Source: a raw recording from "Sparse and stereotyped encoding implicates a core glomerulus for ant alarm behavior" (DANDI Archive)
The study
The authors image the antennal lobe, the brain's first smell centre, in living clonal raider ants (Ooceraea biroi) given alarm pheromones, general odorants or paraffin oil (negative control). They ask how alarm pheromones are represented across glomeruli and how alike this is between individuals.

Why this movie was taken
It is one of many recordings across ants and odours, not chosen for what it shows, so it may be uneventful. A worker 91-98 days into adulthood (line B; ObirOrco-QF2, 15xQUAS-GCaMP6s, ie1-DsRed) received 12% 6-methyl-5-hepten-2-one, an ant alarm pheromone, from 2.3 to 7.3 s. GCaMP6s in olfactory sensory neuron axons brightens as calcium rises. Right antennal lobe, two-photon; up is lateral and right anterior, but the picture may be rotated or mirrored. Left: fluorescence, dim planes brightened up to 5-fold. Right: rise over the first two volumes, black 0% or less to white +150%; falls are not shown. Each frame projects 8 of 33 planes (35-140 µm deep, 15 µm apart), so depth is lost and structures between planes may be missed. 40 volumes, about 1.2 s apart, 0-47.18 s; 0.385 µm per pixel. Sideways shifts were corrected; depth drift and bleaching were not. Movement or drift can cause speckle, patches or bright edges on the right.

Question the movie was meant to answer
Does calcium in the antennal lobe change around the odour, and if so where, when and for how long?

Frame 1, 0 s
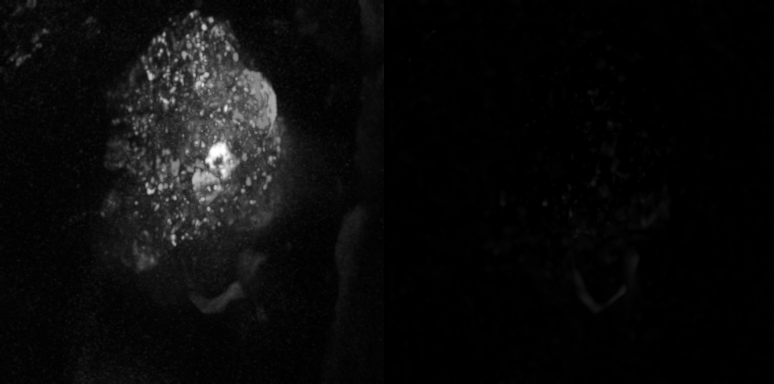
The antennal lobe is where the ant's olfactory sensory neurons (OSNs) deliver smell information to the brain. Their cell bodies sit in the antenna, and their axons end here in glomeruli, dense balls of synapses; in insects generally, each glomerulus collects axons carrying the same receptor. Clonal raider ants have about 500 glomeruli, following their greatly expanded odorant receptor family. Odour binding opens Orco-containing receptor channels, the OSNs fire, and calcium enters their terminals through voltage-gated channels, driving transmitter release. GCaMP6s, expressed through Orco, reports that presynaptic calcium, so this movie shows the input to the lobe rather than the output of its projection neurons. The test is whether 6-methyl-5-hepten-2-one recruits a few glomeruli or many.

The lobe is now at rest, about 2 s before the odour. Resting GCaMP6s outlines a packed lobe with a few bright, glomerulus-sized territories, one near its edge and an adjoining pair deeper inside. That brightness may reflect more sensor, denser axons or higher resting calcium, and does not by itself mean activity. The many small bright spots could be axon swellings or sensor aggregates. The rise map is almost empty, as it must be in a volume that helps define its own baseline; the faint curved band medial to the lobe is probably slight movement.

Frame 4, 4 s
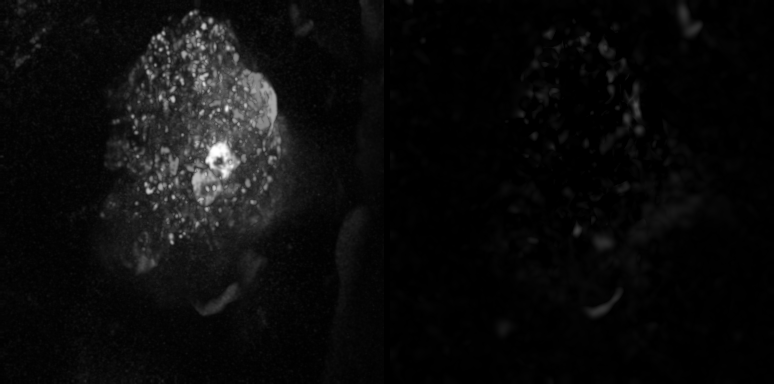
The OSN terminals show no convincing odour response yet, although the odour valve opened about a second ago. The large resting-bright glomeruli hold their brightness, and no whole glomerulus-sized territory fills in on the rise map. Instead, small scattered specks and a thin streak along the lobe margin appear, with different specks in successive volumes. That pattern fits tissue shifting slightly more than calcium entering a shared set of terminals. One faint, compact patch near the medial end could be an early glomerular signal, but it has to persist and grow to count.

Movement is clearly present: the curved structure medial to the lobe changes shape from volume to volume, beginning before the odour, and another structure appears beyond the lobe's lateral side. These may be tracheae or gut-associated tissue shifting through the imaged planes. The delay could reflect odour travel to the antenna plus GCaMP6s's slow rise.

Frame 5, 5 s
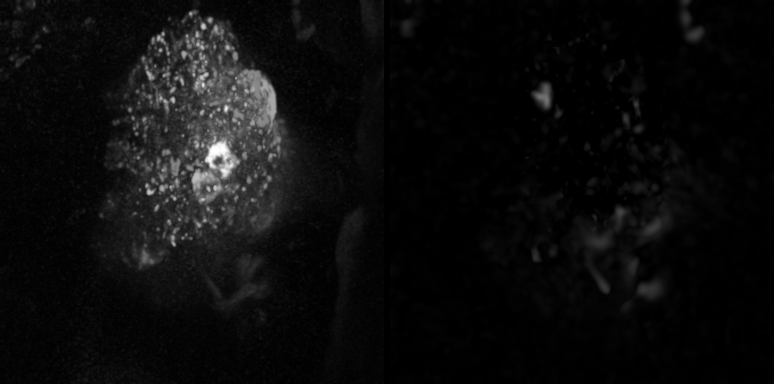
A small group of OSN terminals may now be taking up calcium, about 2.5 s after the valve opened. A compact patch, absent at 4 s, appears inside the lobe near its posterior edge, in the lateral half. It is the strongest rise within the lobe and more solid than the scattered specks, as expected if axons sharing one receptor fire together and fill part of a glomerulus. One volume cannot settle this, because a bright structure shifting into an imaged plane could look the same.

The faint medial patch from 4 s persists and broadens, but it is now surrounded by blurred streaks, while the band beyond the lobe has become branched. Movement therefore probably explains much of the medial signal. The large resting-bright glomeruli show no filled-in rise, and the dimmer member of the deep pair looks slightly fainter, perhaps because of a depth shift. Any early recruitment is sparse.

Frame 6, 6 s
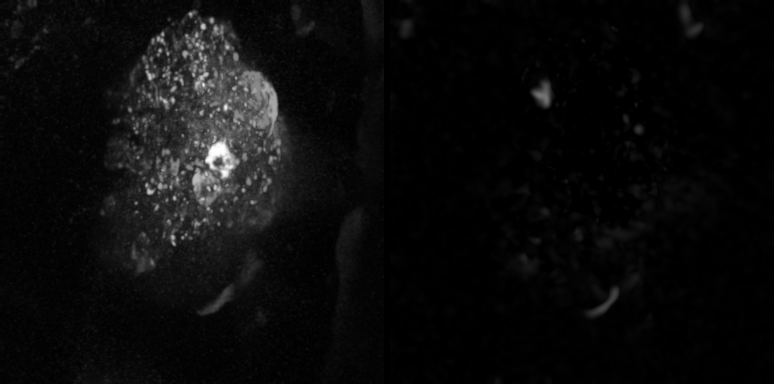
The posterior-lateral OSN terminals now look like a genuine odour response: the compact patch that appeared at 5 s remains in the same place, with much the same notched shape and strength, while odour is still flowing. Over the same interval the medial streaks and patch largely fade and the branched structure outside the lobe becomes a single curved band again. Tissue movement therefore probably explains the medial signal, including the possible early glomerulus I raised at 4 s, whereas the lateral patch does not follow that movement. A lasting local depth shift is still possible.

Holding steady rather than flashing once suggests continued firing, with calcium entry roughly balancing removal, although GCaMP6s's slow decay would also smooth brief bursts. The notch could mean uneven filling of one glomerulus or two neighbours. A small round spot near the anterior edge is too small and isolated to call. The large resting-bright glomeruli still show no rise, so visible recruitment remains very sparse.

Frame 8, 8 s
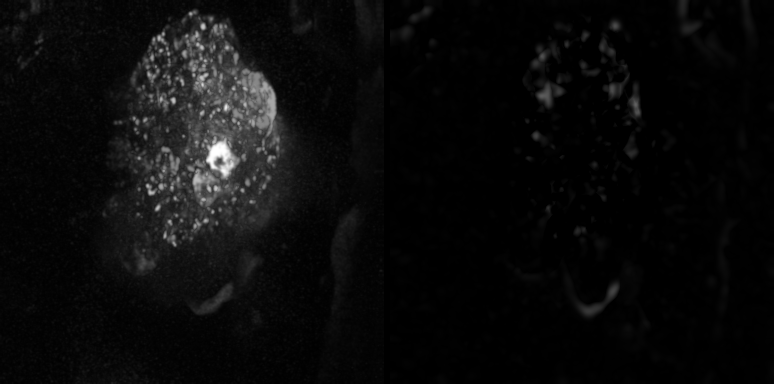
The posterior-lateral OSN terminals probably stay active through the end of the odour. Their compact patch keeps its notched shape at 7 s, then is fainter and more ragged at 8 s, about a second after the valve closed. Calcium clearance as firing falls could explain this weakening, but so could a depth shift, so I would not time the decay from this volume.

The lobe clearly moves at 8 s: its dim posterior side loses signal, while angular fragments appear across its lateral half, including a strip along the border of the large anterior resting-bright glomerulus. That glomerulus itself does not fill in, so new tissue entering the imaged planes is likelier than broad recruitment, although a late response in some terminals remains possible. Diffuse medial patches at 7 s vanish by 8 s as the curved structure outside changes shape, again fitting movement. Only the posterior-lateral patch has lasted across four volumes.

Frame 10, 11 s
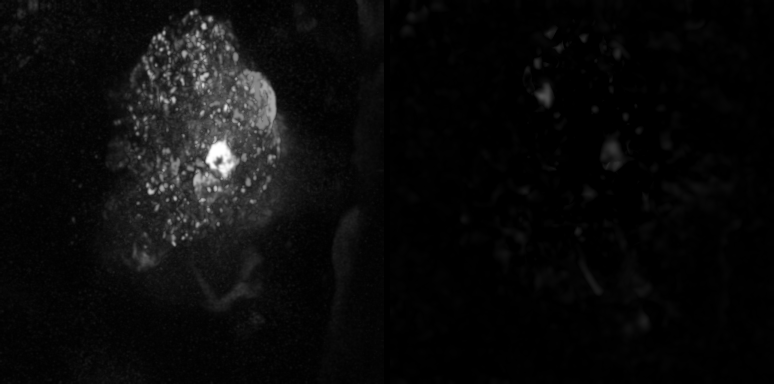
The posterior-lateral OSN terminals still hold raised calcium almost 4 s after the valve closed, but less of it than during the odour. Their compact, notched patch persists at 10 s and stands out cleanly again at 11 s, while the angular fragments across the lateral half mostly fade. The ragged outline at 8 s was therefore movement, but the loss of strength was not: the mean rise is now about 28%, against 45-49% from 5 to 7 s. That drop is what falling OSN firing at the end of the odour should produce. Lingering odour, continued firing or slow GCaMP6s decay could sustain what remains.

The brighter glomerulus of the deep pair now shows its first rise, faint and broken at 10 s and filling much of its territory by 11 s. Its dark centre fills too, and its fluorescence is at least 14% above rest while the whole lobe is about 6% below and its dimmer neighbour about 13% below. A general drift or bleaching would not brighten one glomerulus alone, so its terminals may be gaining calcium in a slow odour response. A local depth shift remains possible because its extreme resting brightness makes it sensitive to small shifts. The large anterior glomerulus still does not fill in.

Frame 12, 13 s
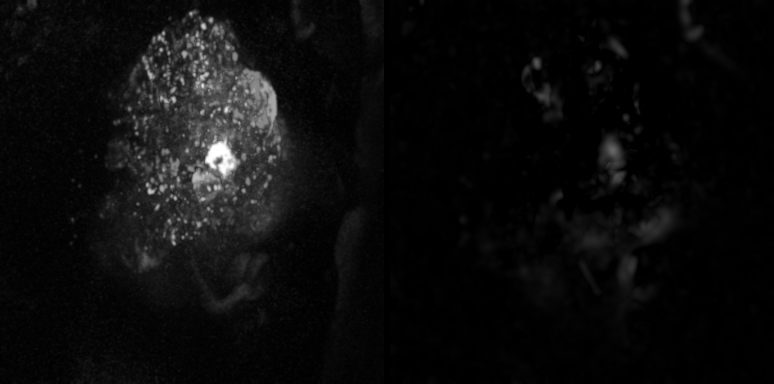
The brighter glomerulus of the deep pair is probably gaining presynaptic calcium slowly, well after the odour. Its rise strengthens at 12 s and again at 13 s, nearly 6 s after the valve closed, even as the curved structure medial to the lobe changes shape twice. Its fluorescence is now at least 19% above rest while the lobe as a whole stays a few percent below. Steady growth in one territory against a slightly dimmer lobe supports calcium over a passing jolt. The patch also splits at 13 s, with a smooth lateral part and broken medial fragments toward its dimmer neighbour, as a shifting border would produce, so movement probably distorts the signal's outline and could contribute to its size.

The posterior-lateral terminals keep their notched patch at 12 s, then look ragged at 13 s, with a thin arc at the posterior edge. The ragged outline is partly movement, which is again strong: diffuse patches spread medially and a structure appears outside the anterolateral side. The decline beneath it looks real, because the rise has slipped to about half its level during the odour. The large anterior glomerulus still does not fill in.

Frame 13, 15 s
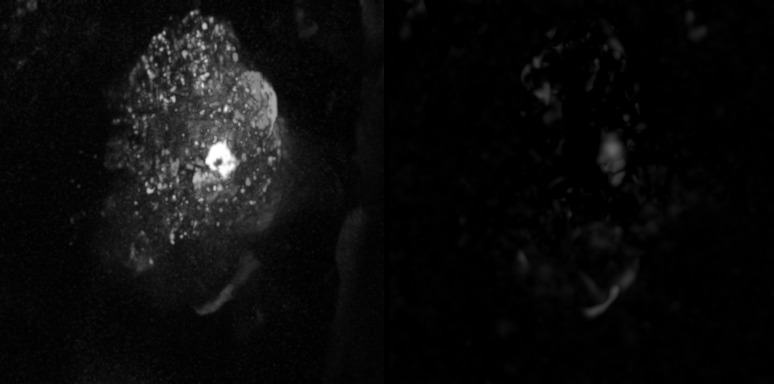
The brighter glomerulus of the deep pair still holds its late rise, now more than 7 s after the valve closed. The smooth lateral part stays filled, and the broken fragments reaching toward its dimmer neighbour shrink to one small wedge behind a sharp dark line. The rise survives as the structure medial to the lobe changes back from branches to a curved band, so a passing jolt does not explain it. Its fluorescence is at least 22% above rest and still creeping up, including in its once-dark centre, which favours calcium spreading through the glomerulus. The wedge with its fixed, sharp edge suggests that a slightly displaced border adds to the picture.

The posterior-lateral OSN terminals remain above baseline, but their patch is still ragged and weaker, at less than half its level during the odour. The diffuse medial patches fade here without any rebound in it. Calcium is therefore probably clearing, though fragments along the anterolateral margin show the lobe has not fully settled.

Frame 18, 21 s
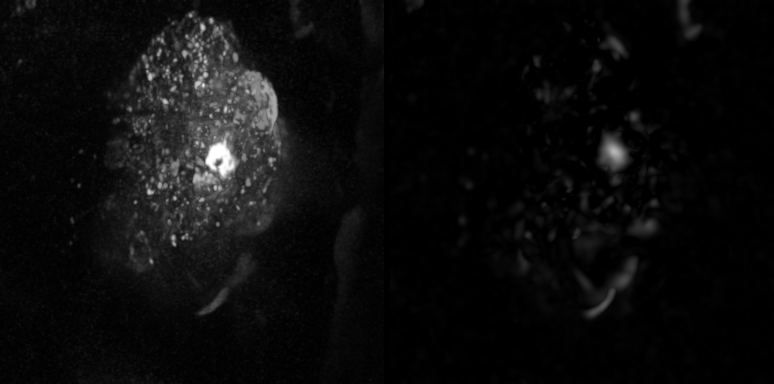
The posterior-lateral OSN terminals are losing their odour-evoked calcium, more than 13 s after the valve closed. Their patch shrinks by 16 s, regains much of its notched outline at 18 s at about half its strength during the odour, and is only a faint smear by 21 s. The 18 s rebound shows that movement hides and reveals part of this glomerulus, but each reappearance is weaker than the signal during the odour, which favours real clearance.

The brighter glomerulus of the deep pair holds its late rise almost unchanged from 15 to 19 s, then at 21 s its patch on the rise map becomes stronger and rounder. Specks break out across the medial half in that same volume, the lobe's posterior side dims and its resting outline shifts, and the glomerulus's total fluorescence does not jump but stays 20-24% above rest. Movement therefore probably explains the sudden step, not renewed calcium entry. The plateau beneath it is another matter: it stays level while the rest of the lobe is about 5% below rest, as sustained calcium in this one set of terminals would.

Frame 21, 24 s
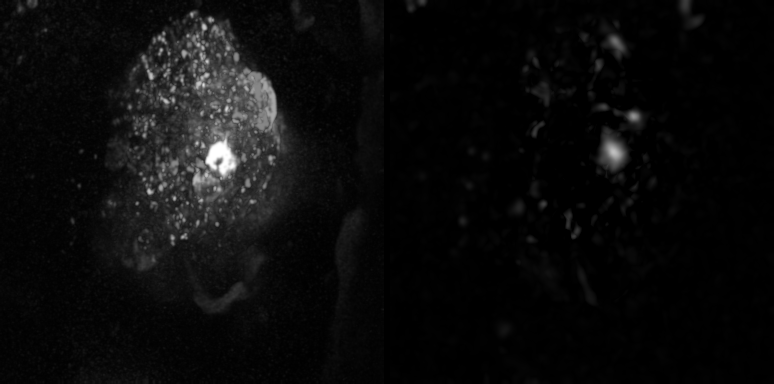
The brighter glomerulus of the deep pair keeps its raised signal to 24 s, nearly 17 s after the valve closed. It softens slightly on the rise map at 22 s, then recovers as a compact patch, while the specks across the medial half thin out and the branched structure outside the lobe returns to a curved band. Its total fluorescence barely moves through these changes, staying at least 22% above rest. GCaMP6s decay alone should not hold a signal this long. Sustained terminal firing, or odour that clears slowly from the sensilla, could do so; strong odour pulses also drive OSN firing that outlasts the pulse in flies [PMC4994068]. A local depth shift is less likely, because the signal has built up and levelled off in one glomerulus while the lobe around it has dimmed slightly.

A small round spot just anterolateral to it, faint from 19 to 23 s, brightens at 24 s with a thin streak beside it. It could be a small group of terminals, but the streak suggests a shifting border. The posterior-lateral OSN terminals retain only a weak wedge, consistent with mostly cleared calcium. The large anterior glomerulus still does not fill in.

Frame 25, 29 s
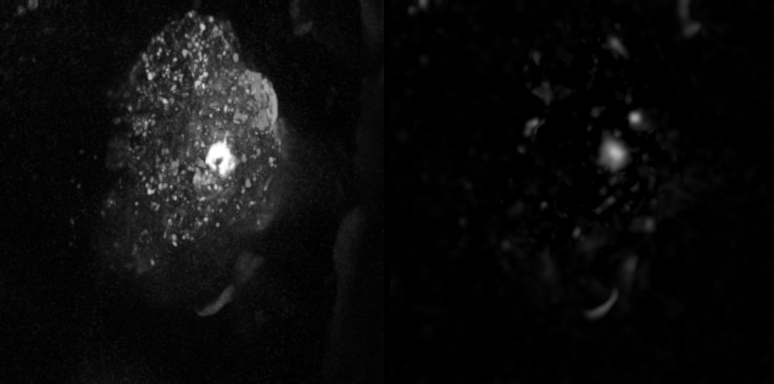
The brighter glomerulus of the deep pair shows no sustained fall in its raised signal, almost 22 s after the valve closed. Its patch dims on the rise map at 27 and 28 s, then recovers by 29 s as specks return across the medial half, so the dip is probably movement rather than a cycle of calcium removal and re-entry; its total fluorescence stays about 20% above rest throughout. A plateau this long is unlike the posterior-lateral response, which declined once the odour stopped. OSNs of different receptor types can differ greatly in how long they respond, so a slow, tonic response is the likelier reading, probably from firing or odour that outlasts the pulse. A lasting local displacement is not excluded by this recording alone.

The small round spot anterolateral to it stays in place through all these volumes while the streak beside it fades, which weakens my shifting-border reading at 24 s. A few terminals may be active independently of the odour, or a bright axon swelling may have settled into an imaged plane.

The posterior-lateral OSN terminals show only a faint wedge that comes and goes, so their calcium probably remains mostly cleared. The large anterior glomerulus still does not fill in.

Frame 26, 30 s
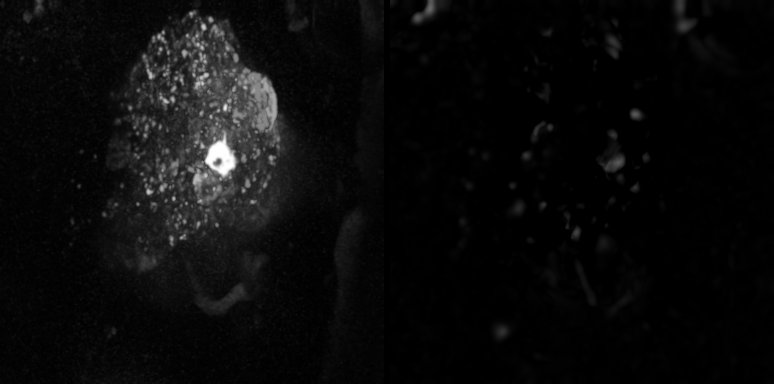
The brighter glomerulus of the deep pair abruptly loses most of its patch on the rise map, but probably not its calcium. Its smooth round patch at 29 s becomes a small, ragged wedge with a separate fragment by 30 s. Ending terminal firing would dim the glomerulus more evenly and gradually. Instead its total fluorescence stays about a quarter above rest, even as the lobe as a whole dims by some 9%. The resting outline changes in the same volume, from a broken ring to a compact, angular body around a dark centre, and the structure medial to the lobe changes from a short band to a wide curve. The imaged planes are therefore probably cutting this glomerulus at a different depth, which disturbs a map that compares each point with its own baseline. That explains the sudden drop without making the long plateau an artefact.

The small anterolateral spot survives but dims and loses its halo. The posterior-lateral OSN terminals show only a thin arc, consistent with mostly cleared calcium, and the large anterior glomerulus still does not fill in. No new group of terminals is convincingly recruited.

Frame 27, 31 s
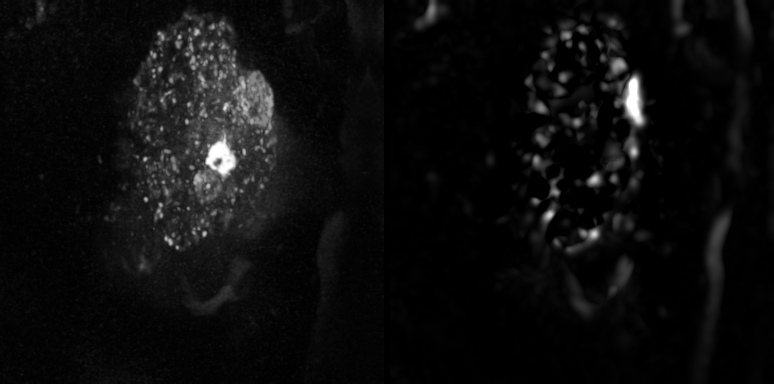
The lobe is displaced strongly here, and I see no convincing new calcium entry into OSN terminals. The strongest rise so far appears along the large anterior glomerulus, but only as a narrow strip on its posterior side; the rest of the glomerulus does not fill in. Its resting outline shifts posteriorly in the same volume, so bright terminals have probably moved into what was dim tissue, whereas a shared odour input nearly 24 s after valve closure should fill more of the territory.

The whole lobe supports this: its posterior side dims and narrows, specks and dark gaps spread throughout it, and long bands appear beyond its anterior side. The small anterolateral spot now merges with the strip's medial end, so it may have been part of that glomerulus's shifting border, not an active group of terminals.

The brighter deep glomerulus keeps only a faint, broken rise on the map, but its fluorescence is still about a fifth above rest while the lobe as a whole falls some 17% below. A raised signal that survives this much displacement is more easily explained by calcium than by its resting position. The posterior-lateral response cannot be judged among the specks.

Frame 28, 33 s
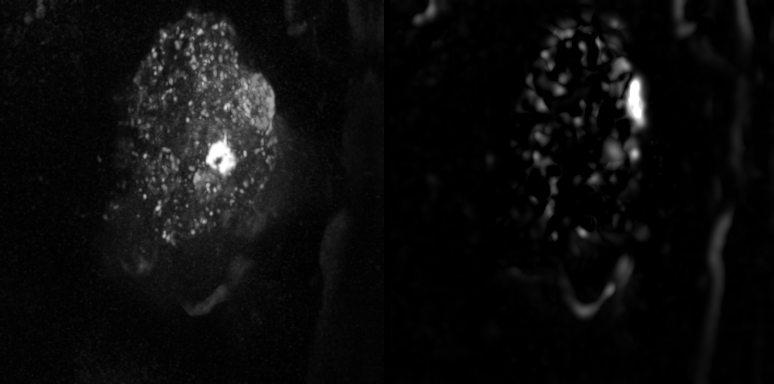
The lobe seems to have stayed in its displaced position, and no new group of OSN terminals is convincingly recruited. The strip along the posterior side of the large anterior glomerulus persists almost unchanged, perhaps slightly narrower, while the rest of that glomerulus still does not fill in. A local calcium rise that lasts would also look like this, but the confinement to one edge still fits bright terminals now lying where dim tissue was.

The brighter deep glomerulus regains a faint, smooth, rounded rise after its broken signal at 31 s. Its total fluorescence hardly changes, about 20% above rest, and its dimmer neighbour stays as faint as before, so neither gains nor loses much calcium here. The medial end of the lobe loses bright specks and the curve medial to the lobe widens, so a small change in depth probably restores the outline of a signal that was there all along. The posterior-lateral response still cannot be separated from the specks, so its recovery cannot be timed here.

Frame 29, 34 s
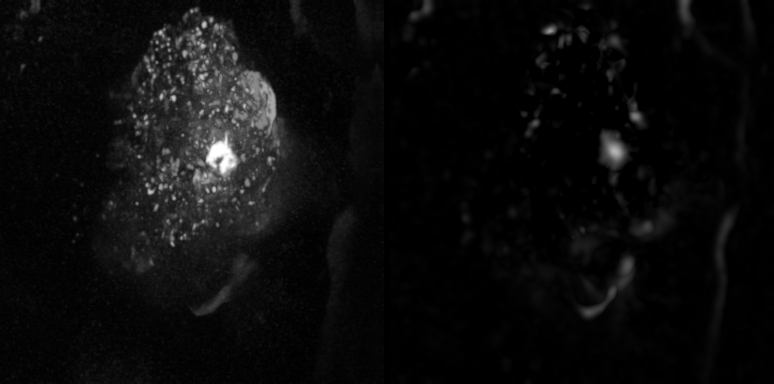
The lobe largely returns from its displacement here, and the apparent activity of the large anterior glomerulus disappears with it. Its saturated strip is lost within one 1.2 s volume, leaving only the small anterolateral spot and a thin streak, while specks clear across the lobe. Calcium clearance read through slow GCaMP6s would probably leave a fading remnant, so this strongly supports a moved border. The displacement at 31-33 s was therefore temporary.

The brighter deep glomerulus behaves differently: it regains a filled, compact rise as the lobe returns. Its fluorescence stayed about a fifth above rest during the displacement and stays there now, so the rebound is probably a sustained calcium signal coming back into clear view, not abrupt renewed firing.

With the specks gone, the posterior-lateral OSN terminals show only small ragged fragments near the posterior edge. Their notched patch has not returned, consistent with mostly cleared odour-evoked calcium.

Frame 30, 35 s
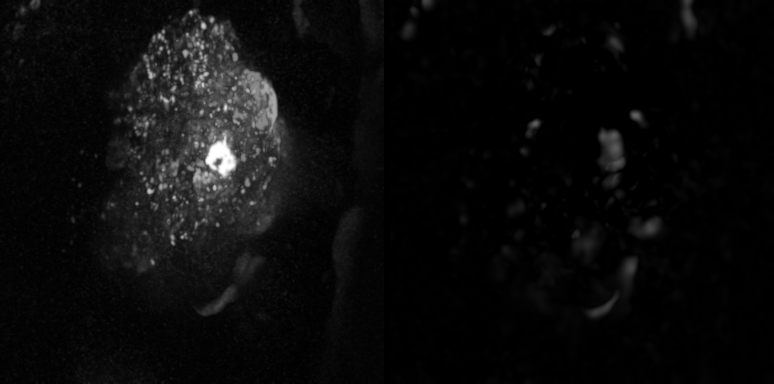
The brighter deep glomerulus keeps its raised fluorescence as the lobe settles further, although its pattern on the rise map changes again. The compact, strong patch at 34 s becomes dimmer and elongated, with a sharp dark line and fragments reaching medially toward its dimmer neighbour, much like the split at 13 s. Its resting outline also changes, closing into a ring around a small dark centre. Falling terminal calcium would not redraw these borders, and the glomerulus as a whole is no dimmer, at about 24% above rest. The shape of the patch therefore follows tissue position, while the raised signal itself persists.

Meanwhile, specks fade across the lateral half and the long band anterior to the lobe disappears. The posterior-lateral OSN terminals show only a thin remnant, consistent with their odour-evoked calcium having mostly cleared. The small anterolateral spot persists without its streak, but remains too close to the large anterior glomerulus's border to call activity. No new terminals are convincingly recruited.

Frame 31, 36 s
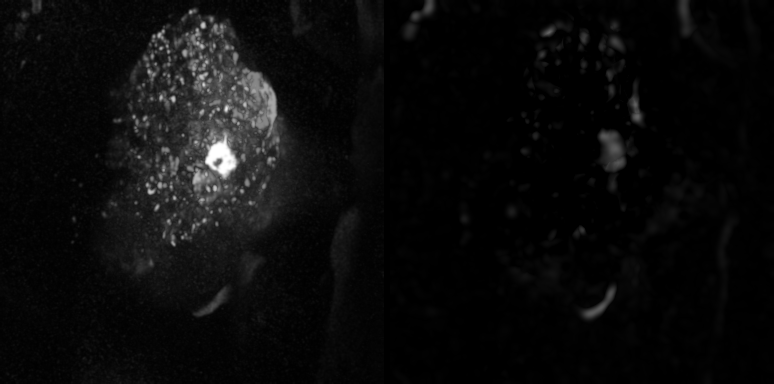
The posterior-lateral OSN terminals now show essentially no remaining odour signal, about 29 s after the valve closed. Their thin remnant at 35 s breaks into faint specks no stronger than those around it. Calcium there has probably returned close to baseline, but this last loss coincides with movement, so it does not time the end of clearance.

Specks return across the lateral end of the lobe, while the diffuse medial patches vanish as the structure outside changes from two arms to one curve. The small anterolateral spot also stretches into a streak along the posterior border of the large anterior glomerulus, the same edge as the 31-33 s strip. That strengthens the moved-border reading over a separate active group of terminals.

The brighter deep glomerulus barely changes: its rise keeps the same outline and sharp dark line, its resting ring holds, and its fluorescence stays about a quarter above rest. With stable borders the signal is steady, which fits a tonic calcium plateau. Some lasting displacement could still shape its outline.

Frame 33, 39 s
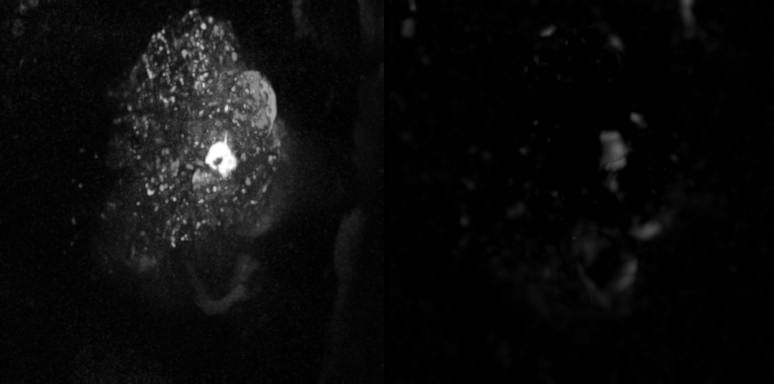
The posterior-lateral OSN terminals show no returning odour signal about 32 s after the valve closed. Specks clear from most of the lateral half by 39 s without uncovering the notched patch, so the loss at 36 s was not just movement clutter. This strengthens the case that their calcium is back near baseline, unless that glomerulus has left the imaged planes.

The brighter deep glomerulus is again steady: its rise, sharp dark line and resting ring barely change, even as the structure medial to the lobe goes from a short curve to a wide, forked one. That structure's movement therefore does not always shift this glomerulus. Its independence from the surrounding movement fits calcium held high in its terminals, long after the odour.

The anterolateral streak shrinks back to a small spot, consistent with a moving border. A blurred patch appears at the lobe's anteromedial edge at 39 s, together with the reshaped structure outside, so it is probably displaced tissue rather than newly recruited terminals.

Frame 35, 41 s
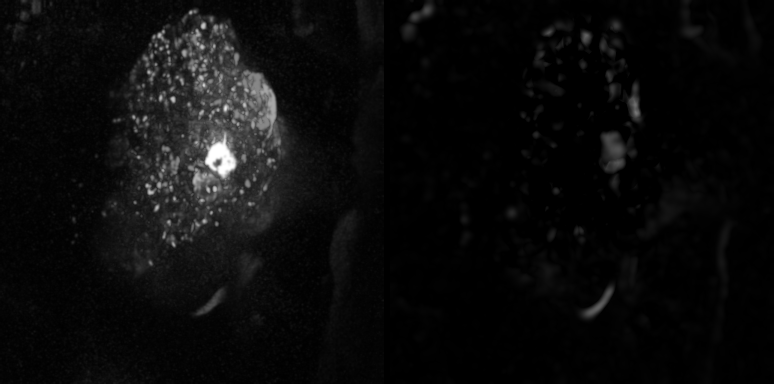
The OSN terminals show no convincing new calcium entry about 34 s after the valve closed; another small lobe movement explains most of what changes. At 41 s specks break out around the lateral half, the lobe's posterior side dims, and the small anterolateral spot gives way to a strip along the posterior border of the large anterior glomerulus. This edge has now brightened repeatedly during movement, including at 8, 31-33 and 36 s, while the rest of the territory stayed unfilled, so a shifted border remains the best reading.

The brighter deep glomerulus keeps its rise, sharp dark line and resting ring through this movement, with at most slight dimming on the map and its fluorescence still about a quarter above rest. Its signal therefore does not follow every lobe movement, which favours a tonic calcium plateau over a displaced border.

The anteromedial patch from 39 s fades by 40 s, supporting displaced tissue. The posterior-lateral OSN terminals show only scattered fragments, without their notched patch, consistent with calcium near baseline.

